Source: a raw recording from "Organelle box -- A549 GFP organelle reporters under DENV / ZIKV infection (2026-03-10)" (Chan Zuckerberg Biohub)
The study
Live A549 human lung adenocarcinoma cells, each well carrying one GFP-tagged organelle marker, were imaged in 3D every 6 hours on a spinning-disk confocal in two uninfected replicate wells, a Dengue-virus well and a Zika-virus well. With the NPM1 marker there are 32 uninfected, 8 Dengue and 16 Zika fields.

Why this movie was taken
It is one field of uninfected control well B1, part of a systematic collection and not chosen for what it shows; it may be uneventful. Left panel: GFP-tagged NPM1, a nucleolus marker, as a maximum projection that may not span the cells' whole depth, shown with gamma 0.7 and fixed contrast; the brightest parts can saturate. Right panel: label-free phase of the same field, a single plane reconstructed from brightfield. 0.353 µm per pixel. There are only 4 frames, at 0, 6, 12 and 18 h after the first, so cells can move, divide or detach unseen between frames. No correction for bleaching, drift or focus was added. Fields of one well may overlap and are not independent replicates.

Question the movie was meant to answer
In cells given no virus, what do the NPM1 signal, cell shape and cell number look like over 18 h, and do they change, as a baseline for the infected wells?

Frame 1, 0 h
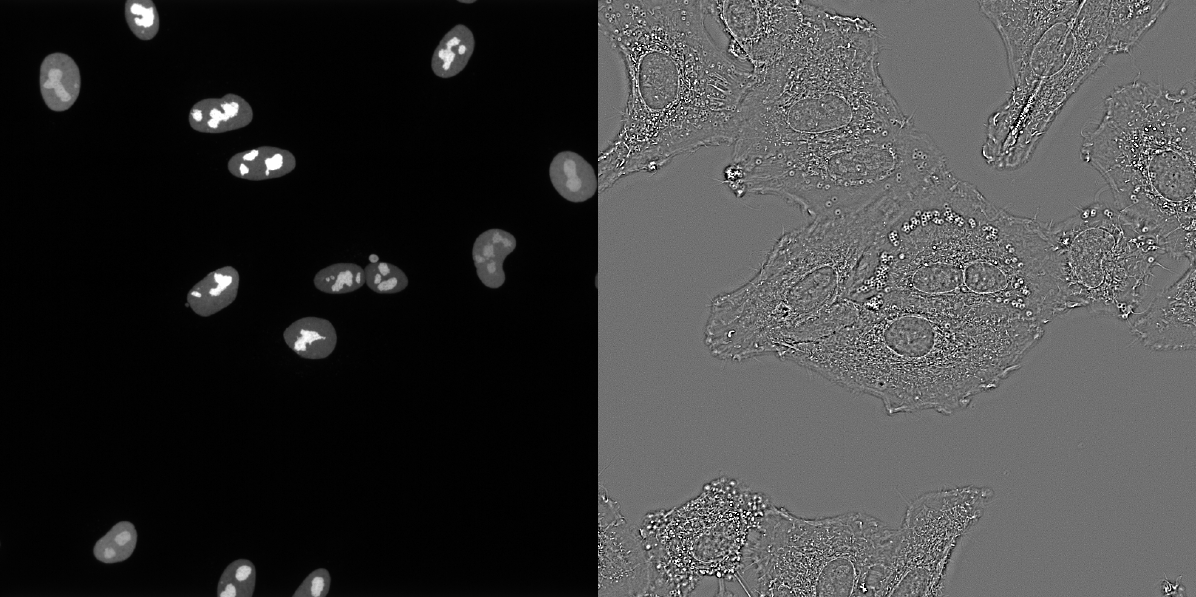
These A549 lung cancer cells are in interphase, with the nucleolar organisation expected of cells making ribosomes. NPM1 is an abundant, mostly pentameric protein that condenses with ribosomal RNA and proteins into the nucleolus's outer granular component, where pre-ribosomal subunits are assembled. It exchanges constantly with the nucleoplasm. In other work, blocking rRNA synthesis makes nucleoli compact and spherical (PMC9385865), stress releases NPM1 into the nucleoplasm (PMC5133708), and mitosis disperses it, so its distribution reports both nucleolar stress and cell cycle. This uninfected well asks how much those features drift without virus.

Here NPM1 fills one to several large, often lobed nucleoli per nucleus over a weaker nucleoplasmic pool, which fits active ribosome production, though the tag does not report transcription. The fifteen or sixteen nuclei, counting those at the edges, differ in total signal and in nucleolus-to-nucleoplasm contrast, probably through unequal tag expression or nucleolar state; saturation hides detail in the nucleoli of five. No nucleus shows the diffuse NPM1 or condensed chromosomes of mitosis.

The cells are flat and spread, with thin lamellae and over 40% of the substrate left to occupy. Two touching nuclei seem to share one cytoplasm ringed by refractile vesicles or droplets, with an NPM1-positive body about 4 µm across beside them. This suggests a binucleate cell with a micronucleus, perhaps from an earlier faulty division, so such abnormalities exist here without infection.

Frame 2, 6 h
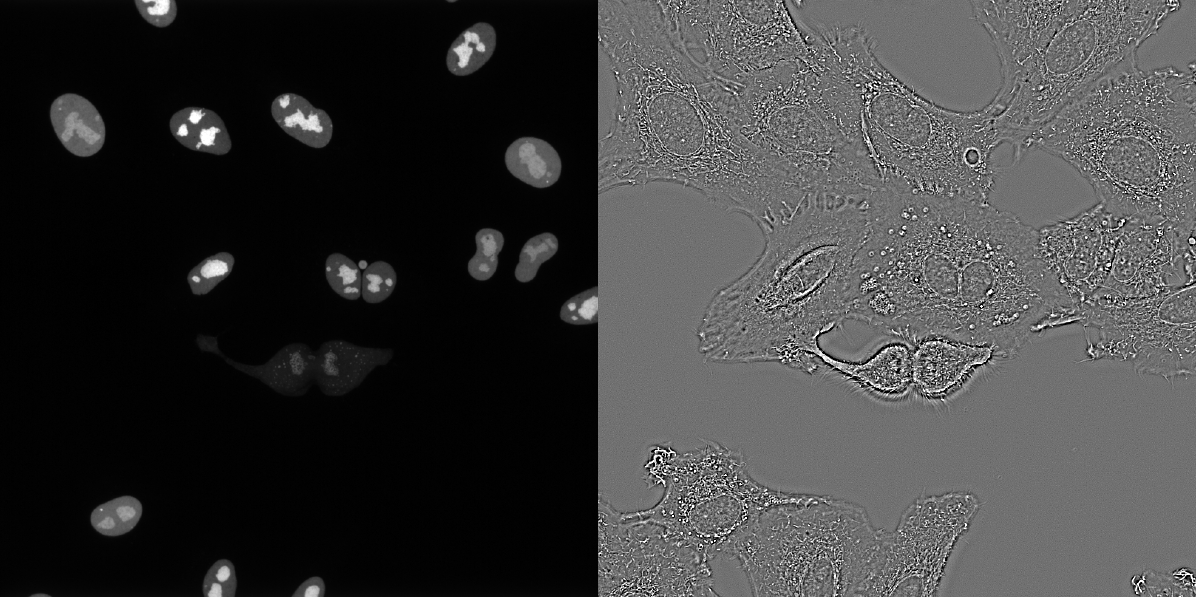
One cell has been caught in late anaphase or telophase: the spread cell below the binucleate one has probably rounded and is splitting in two, with retraction fibres holding it to the substrate and a long tail still attached. Its NPM1 has left the nucleoli and spread through the cytoplasm. Dilution explains much of the dimness, but a maximum projection undercounts protein spread through a thick cell, so the signal cannot show whether any was lost. In other work, CDK1 shuts down rRNA transcription (PMC4449194) and phosphorylates NPM1, and the granular component comes apart. The remaining NPM1 on two facing chromosome sets fits the perichromosomal layer (PMC4032110). The cytoplasmic specks resemble nucleolus-derived foci, which appear once chromosomes separate (PMC3347620); both pools can supply new nucleoli.

On the right, two dim nuclei of about 150 µm² now sit where one kidney-shaped nucleus of about 215 µm² was. Their matching nucleoplasmic NPM1 suggests daughters of an unseen division, though a neighbour could have moved in. The dim nucleus at upper left has grown by about a third, as nuclei do on the way to division.

The binucleate cell keeps its micronucleus but has lost most of its vesicle ring. To its left, a nucleus has shrunk by about a third in outline around a more compact nucleolus, between two ridges visible in phase; squeezing or tilting could explain this as well as stress. Most other nucleoli remain lobed.

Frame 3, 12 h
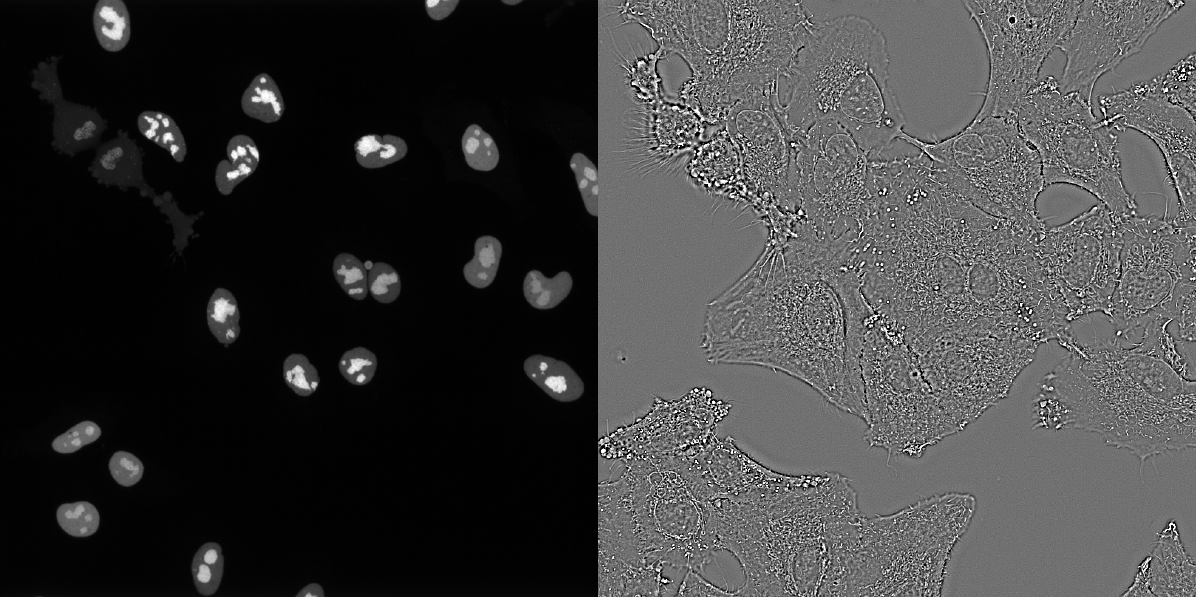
This interval is dominated by division. The cell caught dividing at 6 h has probably finished and rebuilt its nucleoli: two rounded nuclei now lie below the binucleate cell in flat, spread cytoplasm, with NPM1 back in bright, lobed nucleoli. As CDK1 activity falls, rRNA transcription resumes and NPM1 recondenses around it; in other work this takes about an hour or two, so the steps fall between frames.

At upper left, another cell is in late mitosis, with NPM1 spread through retracted, tailed cytoplasm and retained on two chromosome sets. It probably came from the dim, large nucleus nearby.

Other divisions were missed but left traces. At upper right, two nuclei stand where one large dim nucleus was, and faint NPM1, a few percent of the mitotic level, still fills their spread cytoplasm; two lower-left nuclei show the same more weakly. These look like early G1 daughters still clearing NPM1 into the nucleus. The two brightest nuclei near the top have become four smaller ones, each about two-thirds of the old area, as in the known daughters, so they too probably divided. Nuclei have risen from about 18 to 24, and division can account for most of it.

The shrunken nucleus has regained part of its area, about 170 of the original 216 µm², and its nucleolus is lobed again, so the shrinkage is partly reversible; its cause stays open. The two small right-hand nuclei have enlarged, as expected in G1. The binucleate cell keeps its micronucleus and has not divided.

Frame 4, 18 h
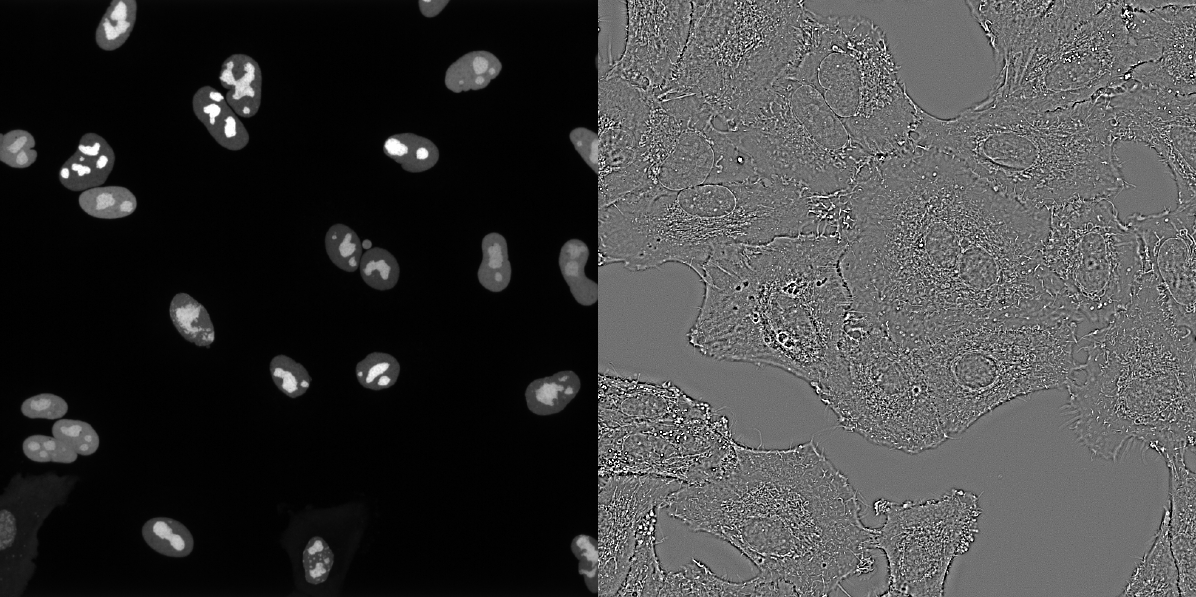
The upper-left division has probably completed: its retracted, tailed cytoplasm is gone, and two nuclei with refilled nucleoli lie there, one at the field edge, in flat cells. Their strong nucleoplasmic NPM1 matches the presumed mother's level and their cytoplasm is empty, so this is more likely an inherited expression level than unfinished recondensation. The upper-right pair has also cleared its cytoplasmic NPM1 and its fully visible nucleus has grown, as early G1 daughters should.

Two cells near the bottom appear to be leaving mitosis, with NPM1 still in spreading cytoplasm. The lower-middle nucleus is small, with bright nucleoli and many small foci that resemble prenucleolar bodies, while the edge nucleus is fainter and granular in a cytoplasm about twice as bright, suggesting a less advanced stage. They are too far apart to assume they are sisters.

The nucleoli of one daughter below the binucleate cell look smoother, and outlines across the field are slightly smoother, but nucleoli have not become fewer. Fusion lowers their number over hours in other human cells (PMC6879204); it is not evident here.

Left of the binucleate cell, the once-shrunken nucleus is near its original area, but its nucleolus is frayed and granular. Its nucleolar signal has fallen while its nucleoplasmic signal has risen slightly, and coarse, vacuole-like granules lie beside it in phase. Prophase disassembly or stress could explain this.

The micronucleus persists. Nuclei number about 25, so this baseline includes division, transient NPM1 dispersal and nuclear abnormalities.

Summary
These A549 cells were cycling, rebuilding their nucleoli after each mitosis. In interphase, NPM1 condenses with rRNA and ribosomal proteins in the granular component, where ribosomal subunits assemble; in other work, CDK1 halts rRNA transcription at mitosis (PMC4449194) and NPM1 joins the chromosome surface (PMC4032110) and cytoplasm until new nucleoli form.

At 0 h every visible nucleus was in interphase, with lobed nucleoli and a weaker nucleoplasmic pool. By 6 h the cell below the binucleate one was in late anaphase or telophase, its NPM1 spread thinly through the cytoplasm and retained on two chromosome sets. By 12 h its probable daughters had flattened and refilled their nucleoli, and an upper-left cell was dividing. Several other divisions had probably come and gone unseen: new pairs at upper right and lower left kept faint cytoplasmic NPM1, and two bright nuclei had become four. By 18 h the upper-left division had probably finished, and two cells near the bottom with cytoplasmic NPM1 appeared to be leaving mitosis.

Cells moved considerably and spread from roughly 55% to 80% of the field, but gaps remained. The binucleate cell never divided. Six-hour intervals hid mitotic entry and most of nucleolar reassembly, so lineages are inferred.

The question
The movie answers it partly. In interphase, NPM1 stayed mainly nucleolar in all four frames, with large cell-to-cell differences. Nuclei followed throughout lost only about a tenth of their nucleoplasmic signal, which bleaching could explain; saturation and the projection prevent firm intensity claims. Mitosis dispersed NPM1 in one cell at 6 h and one at 12 h, and probably explains it in two at 18 h; two pairs of probable early G1 daughters at 12 h still held a trace in the cytoplasm. Two other control fields, one from each well, also contain cells with dispersed NPM1, so this is not peculiar to this field and should not be read as a virus effect by itself. Nucleolar outlines were slightly smoother at 18 h without becoming fewer, and one nucleolus was frayed.

Most cells stayed flat; dividing cells contracted, then spread again. Nuclei, counting edges, numbered about 16, 18, 24 and 25. Division can account for most of the jump between 6 and 12 h, but cells also crossed the edges, so this is not a growth rate. No death was evident, though unseen loss is possible. One field cannot set the well's baseline.

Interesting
1. The binucleate cell keeps an NPM1-positive micronucleus, about 4 µm across, in all frames. Its NPM1 is at least twice the nucleoplasmic level of its sister nuclei but forms no distinct nucleolus. Retained NPM1 suggests a largely intact, import-competent envelope, perhaps enclosing rDNA. Persistence is clear; envelope state and contents are guesses. Lamin B1 staining, an NLS reporter and rDNA FISH would test them.

2. The nucleus left of the binucleate cell shrank from about 216 to 146 µm² by 6 h, regained about 170 by 12 h and 200 by 18 h, when its nucleolus was frayed beside coarse phase granules. This could be prophase or nucleolar stress; the early shrinkage could also be squeezing or tilting. Confidence in each is low. Ten-minute imaging with a DNA dye, phospho-histone H3 and nascent-rRNA labelling would separate them.

3. Spreading may outpace NPM1 import after mitosis. At 18 h the lower-middle cell is already flat, with bright nucleoli but NPM1 still in its cytoplasm, and two spread pairs at 12 h held a fainter trace. The upper-right pair lost it by 18 h, which argues against lasting overexpression or a permanently leaky envelope; confidence is moderate, as these divisions were unseen. In other cells NPM1 stays in cytoplasmic nucleolus-derived foci into G1 (PMC3347620), so slow release from these could contribute. Frequent imaging with an NLS reporter and endogenous NPM1 staining would distinguish these.

